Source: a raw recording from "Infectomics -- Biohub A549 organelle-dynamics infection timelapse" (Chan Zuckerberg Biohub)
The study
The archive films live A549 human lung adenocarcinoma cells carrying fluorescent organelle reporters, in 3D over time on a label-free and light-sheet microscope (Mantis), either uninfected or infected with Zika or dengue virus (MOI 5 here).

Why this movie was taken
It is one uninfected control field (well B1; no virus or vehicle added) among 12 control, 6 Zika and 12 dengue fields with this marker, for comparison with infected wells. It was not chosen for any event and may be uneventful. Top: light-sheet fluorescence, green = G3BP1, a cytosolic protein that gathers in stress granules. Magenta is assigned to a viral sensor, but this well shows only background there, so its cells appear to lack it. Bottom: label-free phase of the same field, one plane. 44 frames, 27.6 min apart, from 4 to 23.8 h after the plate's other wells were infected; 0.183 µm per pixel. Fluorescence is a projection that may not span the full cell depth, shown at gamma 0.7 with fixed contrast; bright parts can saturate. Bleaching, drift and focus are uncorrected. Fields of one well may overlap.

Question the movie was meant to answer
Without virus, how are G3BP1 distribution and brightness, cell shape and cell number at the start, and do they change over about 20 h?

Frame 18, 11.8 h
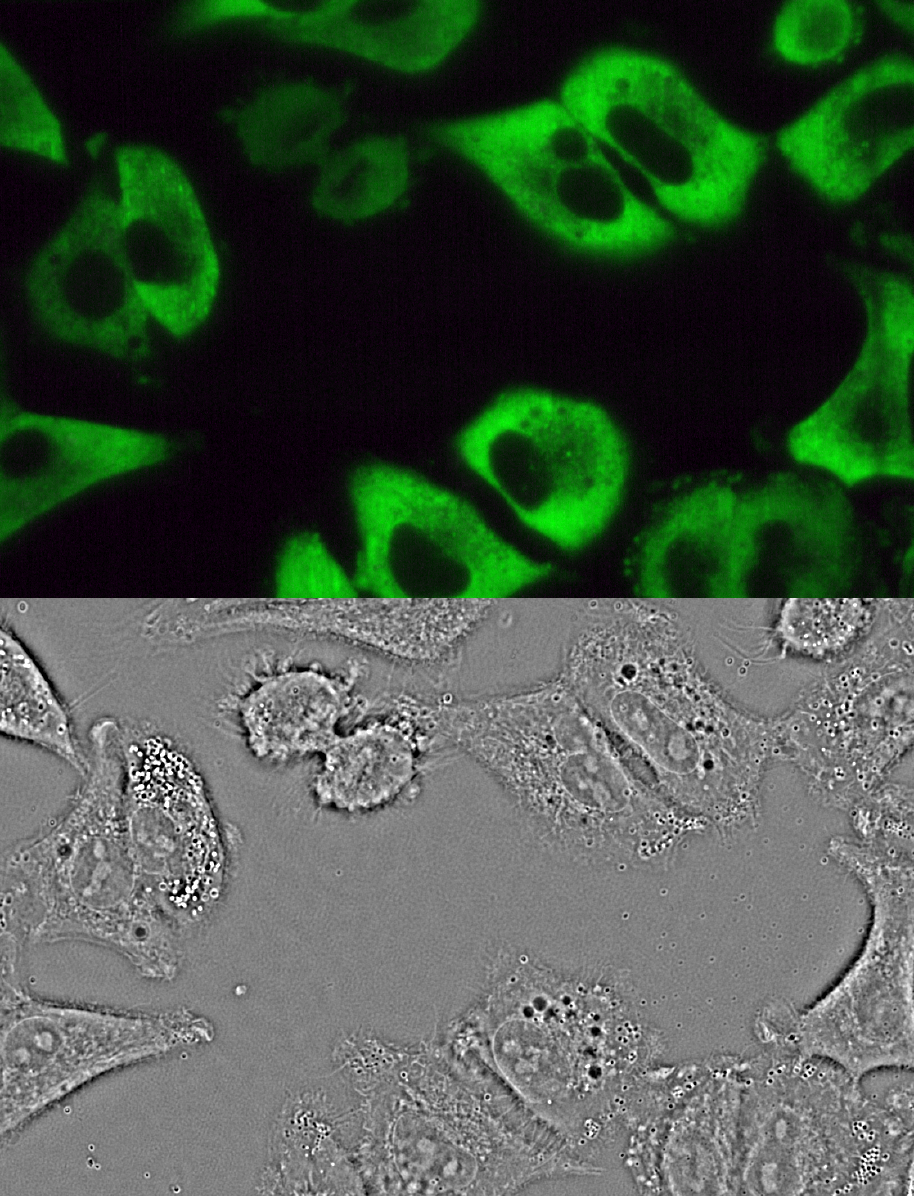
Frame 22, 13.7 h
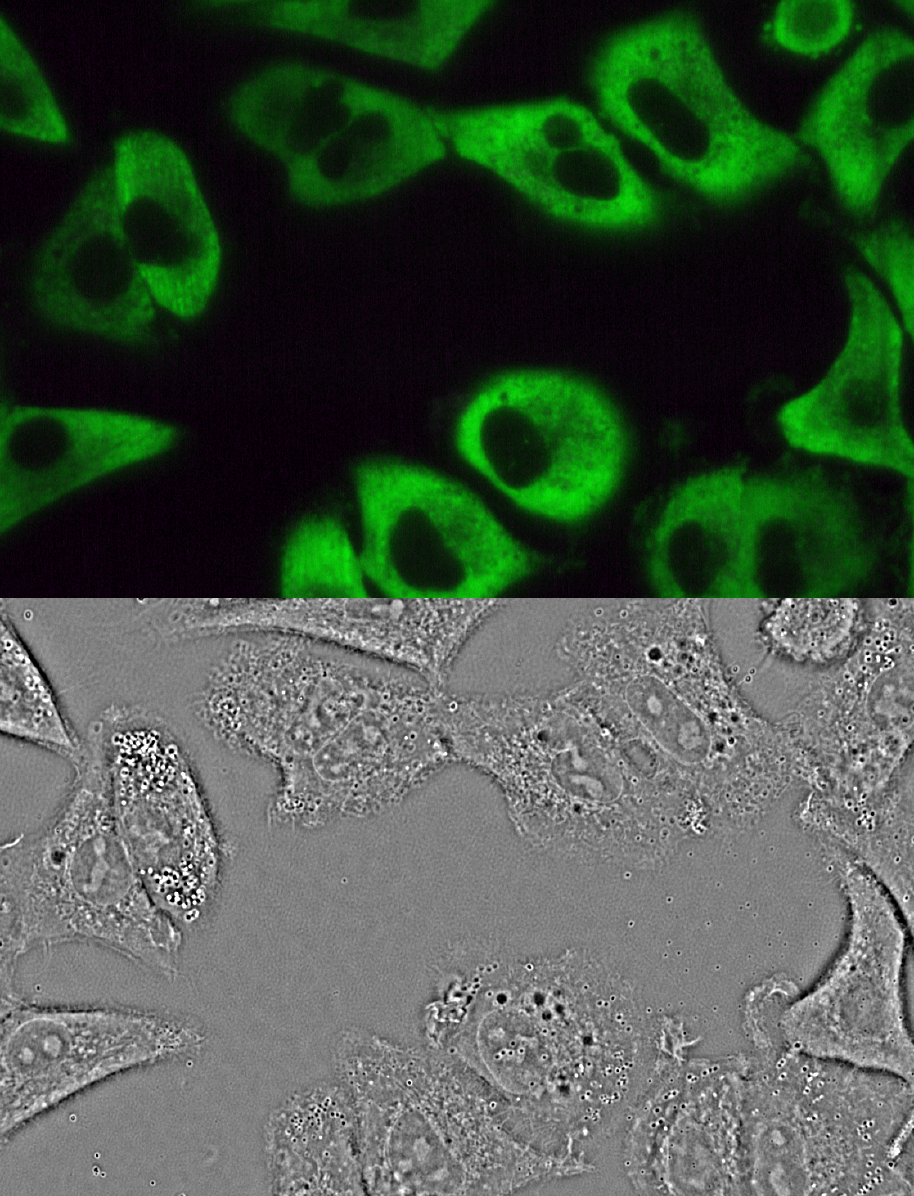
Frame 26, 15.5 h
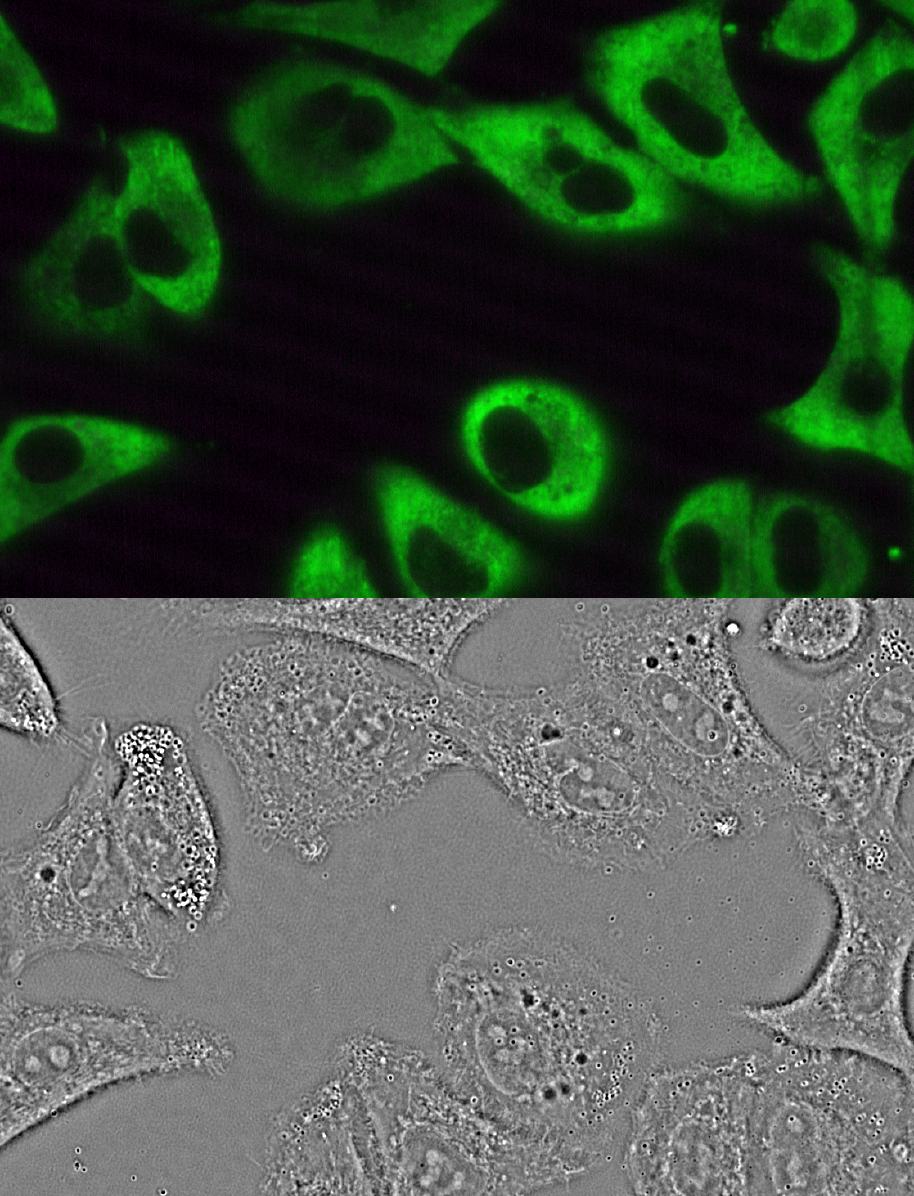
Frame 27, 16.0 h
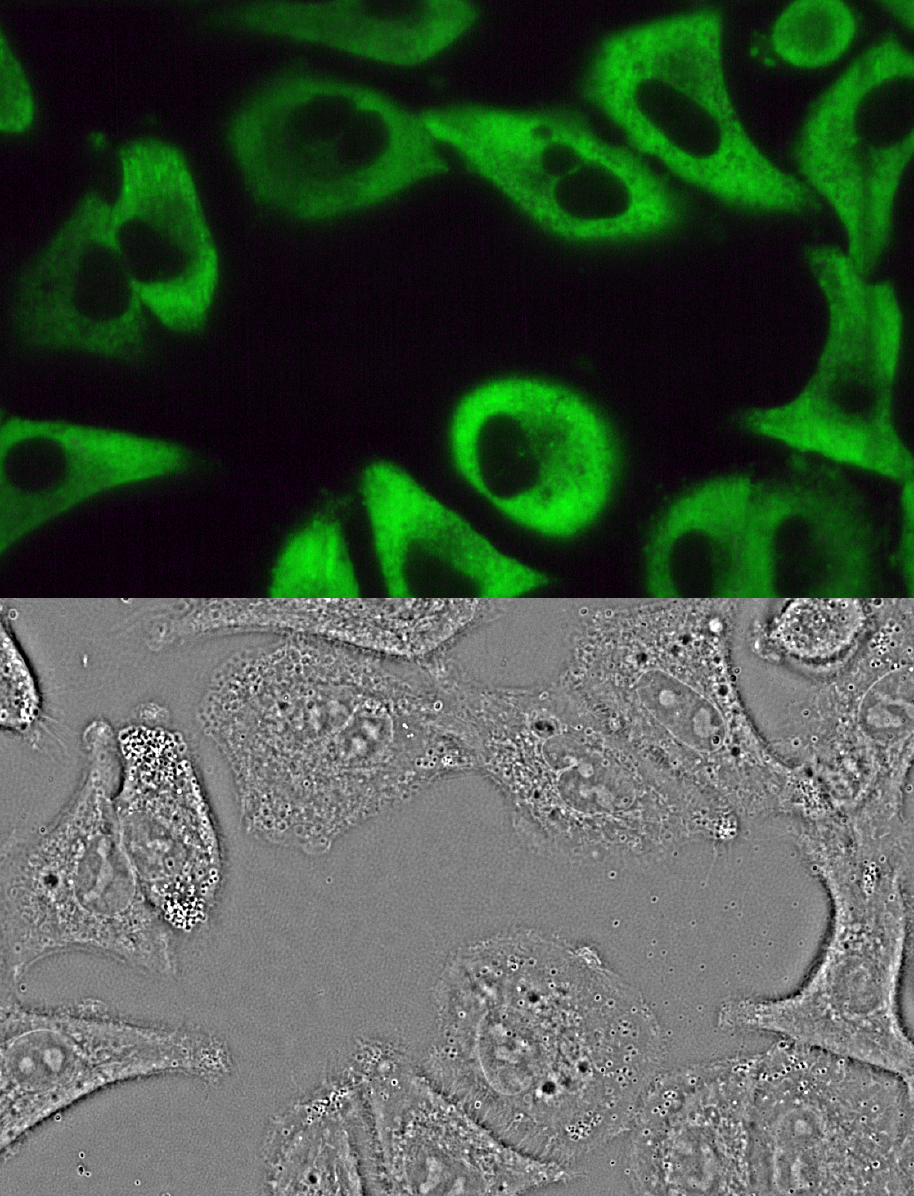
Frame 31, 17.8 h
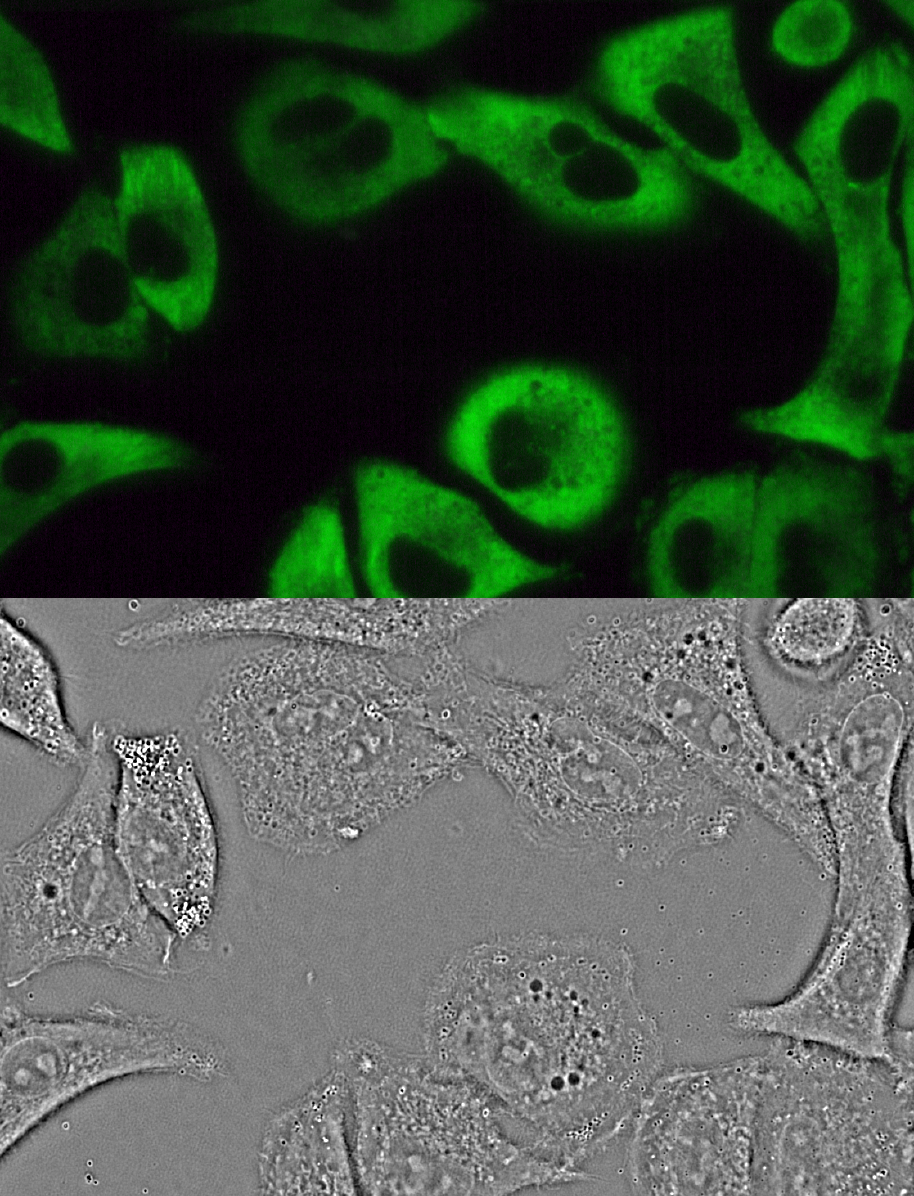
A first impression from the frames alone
Two separate-looking daughters become what looks like one binucleate cell. Seen: two blebbing bodies lie side by side at 11.8 h, a slit separates them to 13.2 h, and the slit is gone by 13.7 h. From 14.1 h to the end, two adjacent G3BP1-free nuclei share one G3BP1 outline, and phase shows no boundary between them. Established: a furrow can regress before abscission and leave a binucleate cell. Inference: about two hours of apparent separation makes this a late regression rather than failed furrowing, perhaps through a persistent bridge, trapped chromatin or light stress. It would show ploidy rising in an uninfected control.

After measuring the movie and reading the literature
Two daughter cells reopen into one binucleate cell
In one well of uninfected lung cancer cells, 2 of about 13 divisions followed by eye ended with daughters that had been apart for about two hours merging into what looks like one cell with two nuclei, though continuity was not tested directly and the connecting bridge was seen in only one of the two.

The deciding tests (z-stack membrane check, membrane or midbody marker, photobleaching) cannot be run on these projected files, and the one proxy available, equalising G3BP1 brightness, did not come out in favour of fusion.

What is seen: an uninfected A549 cell rounded up at 11.4 h and cleaved by 11.8 h into two blebbing bodies. From 12.3 to 13.2 h these were two re-spread daughters, each with a nucleus, divided by a dark slit in G3BP1 and phase. At 13.7 h the slit had gone, leaving a notch in the outline; from 14.1 to 23.8 h two nuclei sit in one outline. Slit depth fell from 0.52-0.64 to zero or below between frames 21 and 22 and stayed there.

What speaks against one cytoplasm: two other pairs in the same movie lose a visible boundary for hours and show it before or later, and the measure also drops to zero for them and sometimes misses a visible slit. G3BP1 stayed brighter on the right (left/right 0.46-0.94 after merging), though a bright neighbour spoils this test. Late profiles are graded, without a dark notch.

The best support is a second cell in another field of the same well, field_B_1_002000. It is mitotic at frame 8; its daughters keep a thin bridge with a midbody-like spot through frame 12. The neck widens to 5.9 µm at frame 13 and 13.4 µm at frame 14, and the nuclei come together and stay so to frame 44. Cleavage to reopening took about 2 h in both. Late regression of an unsevered bridge is the best explanation, about 80% for the focal cell and 92% for the second.

Could processing have made it? The fluorescence projection could blur an oblique boundary, so it could hide a membrane in the focal cell. It could not produce the whole sequence, because single-plane phase shows the same slit loss and, in the second cell, the same bridge opening. Sampling at 27.6 min hides how the joint reopened. Frames were not averaged by me.

Count: 2 of about 13 divisions in three fields of one well (1 of 3, 1 of 2, 0 of about 8). B4 was too crowded to score and dengue was not seen, so nothing is claimed beyond well B1.

This is known biology: in PMC5355243 0.92% and 7.19% of untreated HBEC and MeT5A divisions ended binucleate, and in asbestos-treated HBEC bridges lasted 165 ± 111 min before regressing. What is new is only two examples in A549. The record has no paper. Trapped chromatin, light stress and rising ploidy remain untested.

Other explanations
(1) Two daughters pressed together with an invisible boundary, about 0.16 for the focal cell. For: two other pairs in this movie lose the slit for about 3-7 h; left/right brightness stays unequal; projection can blur an oblique boundary. Against: none returns in 10 h, the outline notch vanishes, the nuclei rearrange as a pair, and in the second cell the bridge visibly widens.
(2) True cell-cell fusion after complete abscission, about 0.03. For: separation looked complete at frames 19-21. Against: 2 h is within published bridge lifetimes, and the second cell keeps a bridge.
(3) Focus or spliced-frame artefact as the source of the whole sequence, below 0.01. Against: G3BP1 and single-plane phase agree, neighbours stay continuous across frames 21-22, and it lasts 23 frames.
Cause: light stress, chromatin trapped in the bridge and a baseline A549 failure rate cannot be told apart. No chromatin bridge was seen, but there is no DNA marker and frames are 27.6 min apart.

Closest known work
Nearest: PMC5355243 (opened at passages). Live imaging of HBEC and MeT5A cells: cytoplasmic bridges regress and give binucleated cells; bridge stage before regression 165 ± 111 min (HBEC) and 354 ± 376 min (MeT5A), chrysotile-treated; untreated cells become binucleate in 0.92% (HBEC) and 7.19% (MeT5A) of divisions. Same: sequence, delay of hours, occurrence without treatment. Differs: cell line and asbestos focus. Left as new: only two further examples, in A549 reporter cells.
PMC4910772 (opened at passages): nanotube-treated MDA-435; a division with a fibre bridge took almost 3 h. Differs: no binucleated cells among untreated cells.
PMC5412395 (opened at passages): review; v-Src causes furrow regression and binucleation. Differs: oncogene-induced.
PMC5192180 (abstract only): abscission checkpoint failure gives a binucleate outcome.
PMC5438690 (abstract only): more binucleated cells in tumour spheroids.

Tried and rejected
Slit depth as proof of fusion: rejected, control pairs also drop to zero and visible slits were missed. Left/right G3BP1 equalisation: came out against fusion, but confounded by a bright neighbour and cell thickness. Automatic nucleus detection: failed for merged holes and picked wrong spots in some bright-pair frames; hand-placed centres were used for the focal cell. B4 outcomes, including a suspected binucleate pair in field_B_4_000001: unsettled, further pictures unavailable. Dengue comparison: no pictures. Chromatin bridge: not seen, not excluded.

